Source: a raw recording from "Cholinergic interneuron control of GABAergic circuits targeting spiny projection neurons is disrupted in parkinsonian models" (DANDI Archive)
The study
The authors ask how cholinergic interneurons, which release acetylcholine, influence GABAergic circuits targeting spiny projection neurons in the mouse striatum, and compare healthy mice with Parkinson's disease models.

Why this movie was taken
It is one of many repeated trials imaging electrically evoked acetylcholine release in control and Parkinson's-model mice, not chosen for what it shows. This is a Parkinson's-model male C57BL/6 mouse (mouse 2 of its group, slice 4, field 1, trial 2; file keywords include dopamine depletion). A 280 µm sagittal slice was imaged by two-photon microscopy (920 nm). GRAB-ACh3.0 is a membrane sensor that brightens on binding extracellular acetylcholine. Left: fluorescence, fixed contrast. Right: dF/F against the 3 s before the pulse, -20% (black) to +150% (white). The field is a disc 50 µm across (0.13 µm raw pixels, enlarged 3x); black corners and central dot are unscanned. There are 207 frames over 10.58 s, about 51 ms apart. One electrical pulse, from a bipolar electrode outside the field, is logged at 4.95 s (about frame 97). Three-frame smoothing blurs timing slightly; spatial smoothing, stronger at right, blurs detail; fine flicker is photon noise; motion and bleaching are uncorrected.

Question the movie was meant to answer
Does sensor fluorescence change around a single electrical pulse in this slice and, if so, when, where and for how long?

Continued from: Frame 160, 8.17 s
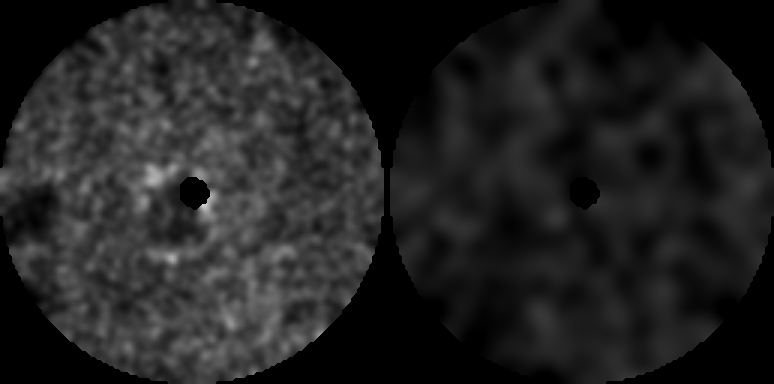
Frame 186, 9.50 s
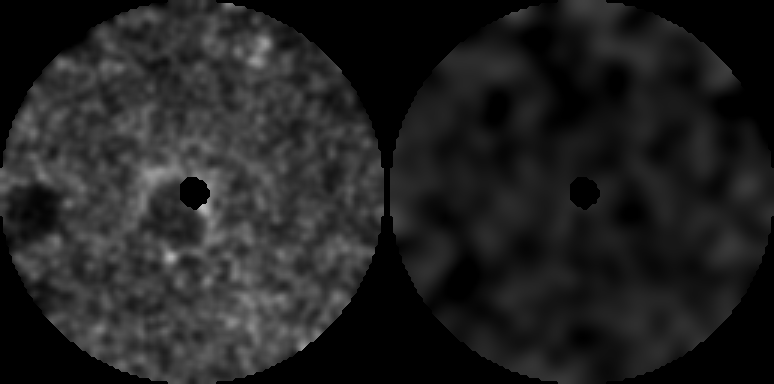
The neuropil stays at rest from 8.17 to 9.50 s, about 3.2 to 4.6 s after the logged pulse, with no late acetylcholine release or abrupt dip. The sensor reads mostly about -15 to +10% dF/F, and its faint patches shift between sampled moments. The field average at 9.50 s is about 4% below the reference level. This small dimming is real but gradual, and continues the decline already present before the pulse, so slow bleaching is the likeliest cause; a slow fall in tonic acetylcholine cannot be ruled out.

The spot on the central cell's rim and a small cluster near the margin, far from both cell bodies, keep their places in raw fluorescence. Neither brightened clearly with the evoked response, so they are probably sensor held inside cells or autofluorescent material rather than surface membrane reporting acetylcholine.

One pulse therefore evoked a single field-wide transient, peaking within about 0.1 s and largely gone by 1 s. This suggests brief release followed by clearance, probably by acetylcholinesterase. Without a control trial, it cannot show whether dopamine depletion altered the size or duration of release.

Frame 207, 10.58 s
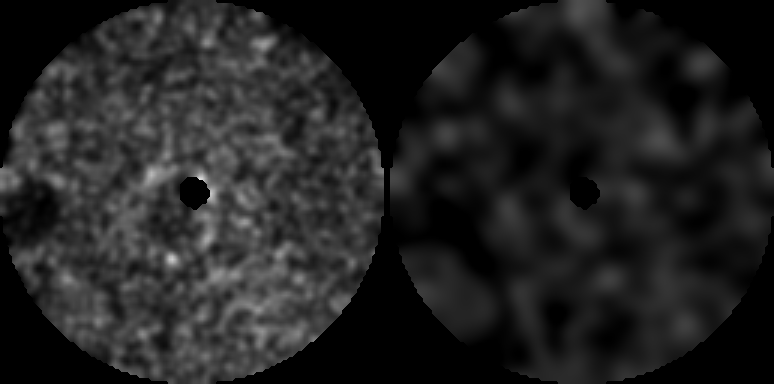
The neuropil stays at rest to the end of the recording, 5.6 s after the logged pulse, with no late acetylcholine release or abrupt dip. Through 10.37 s the sensor remains mostly within about -15 to +10% dF/F, its average about 4% below the reference level as the slow decline continues. At 10.58 s contrast increases in both directions, with patches near 25-30% beside others below baseline, but the last frame has fewer neighbours to average with, so this is probably photon noise rather than scattered release. Both probable cell bodies and the bright rim spot stay in place.

The cholinergic axons in this dopamine-depleted slice could therefore still release acetylcholine together, and the evoked signal ended within about 1 s, with no change in tone that stands out from the slow drift. The quiet tissue fits continued clearance, probably by acetylcholinesterase, balancing any tonic release, but interneuron firing remains unseen. Only repeated trials could show whether the weakly responding sector is a stable feature, and blocking acetylcholinesterase or the autoreceptors would test what limits the transient.

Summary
Cholinergic interneurons spread fine, highly branched axons through striatal neuropil. GRAB-ACh3.0 on the membranes there reports acetylcholine reaching them. From 0 to 4.83 s the tissue rested, with no resolvable release, although asynchronous tonic release could hide in the noise. The pulse, logged at 4.95 s, very probably drove many axons to release together. A weak rise at 4.88 s was probably its smoothed leading edge. By 4.93 s much of the central neuropil read 50-80% dF/F, and by 4.98 s nearly the whole field responded. The field average peaked at about 86% at 5.03 s, mostly 75-100%, with patches up to about 145%. It fell to half by about 5.28 s, a tenth by 5.70 s and near baseline by 5.96 s, with an exponential time constant of about 0.3 s. Acetylcholinesterase probably cleared the transmitter, while sensor unbinding added lag; inhibiting this enzyme prolongs the signal in other striatal slices (PMC13449880). Two probable cell bodies stayed dim and fixed. The neuropil then rested until 10.58 s, without a second wave, while fluorescence kept sinking by a little under 1% per second, as it had before the pulse.

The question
Yes: this movie clearly shows one transient increase in fluorescence around the pulse. It begins at about the logged pulse time (4.88-4.93 s), fills nearly the whole 50 µm field by 4.98 s, peaks by 5.03 s and ends within about 1 s (5.19, 5.70 and 5.96 s show the fall). Slow drift and the absence of measurable movement cannot account for it. "Where" is answered only partly: the response is broad but uneven, and individual release sites are not resolved. The centre-first onset is probably scan order, since other recordings, including a control, share it. Smoothing and scan timing limit onset to about a frame or two. One trial cannot show whether dopamine depletion changed the response: five other recordings peaked anywhere from 22% (a control) to 99% (another Parkinson's-model mouse), and two other fields of this same mouse reached only 24-34%. Without a blocker, acetylcholine's role rests on the sensor's known specificity.

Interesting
1. Neuropil around the central cell responded weakly over about 14 µm, wider than the hollow, and looked near baseline early (5.19-5.55 s). Its decay rate matched the rest of the field, so it responded less rather than cleared faster. Its resting fluorescence was not low, so too little labelled tissue is not the reason; fewer cholinergic varicosities, or fluorescence that cannot respond, could be. Some bright rim spots hardly responded at all. Confidence is fairly high that the zone is real, low on cause. Repeat trials, bath-applied acetylcholine to map sensor capacity, and later ChAT or VAChT staining would help.

2. One marginal sector stayed weak from rise through decay (4.93-5.24 s), perhaps marking sparser or unrecruited axons. Its weakest part surrounds a bright cluster that barely responded, so unresponsive fluorescence may contribute. Confidence is fairly high for this trial, because the response pattern recurs in frames sharing no raw data, but low on cause. Moving the electrode or field would separate axon recruitment from scan-edge effects.

3. No dip or rebound larger than about 2% of resting fluorescence followed the transient in the field average. In other slices, dopamine promotes a pause in interneuron firing through D2 receptors after thalamic input (PMC12187130), so its loss might remove a pause here, but a smaller dip would be missed. Confidence is low. Averaging trials, comparing control slices with and without a D2 blocker, and recording interneuron spikes would test this.

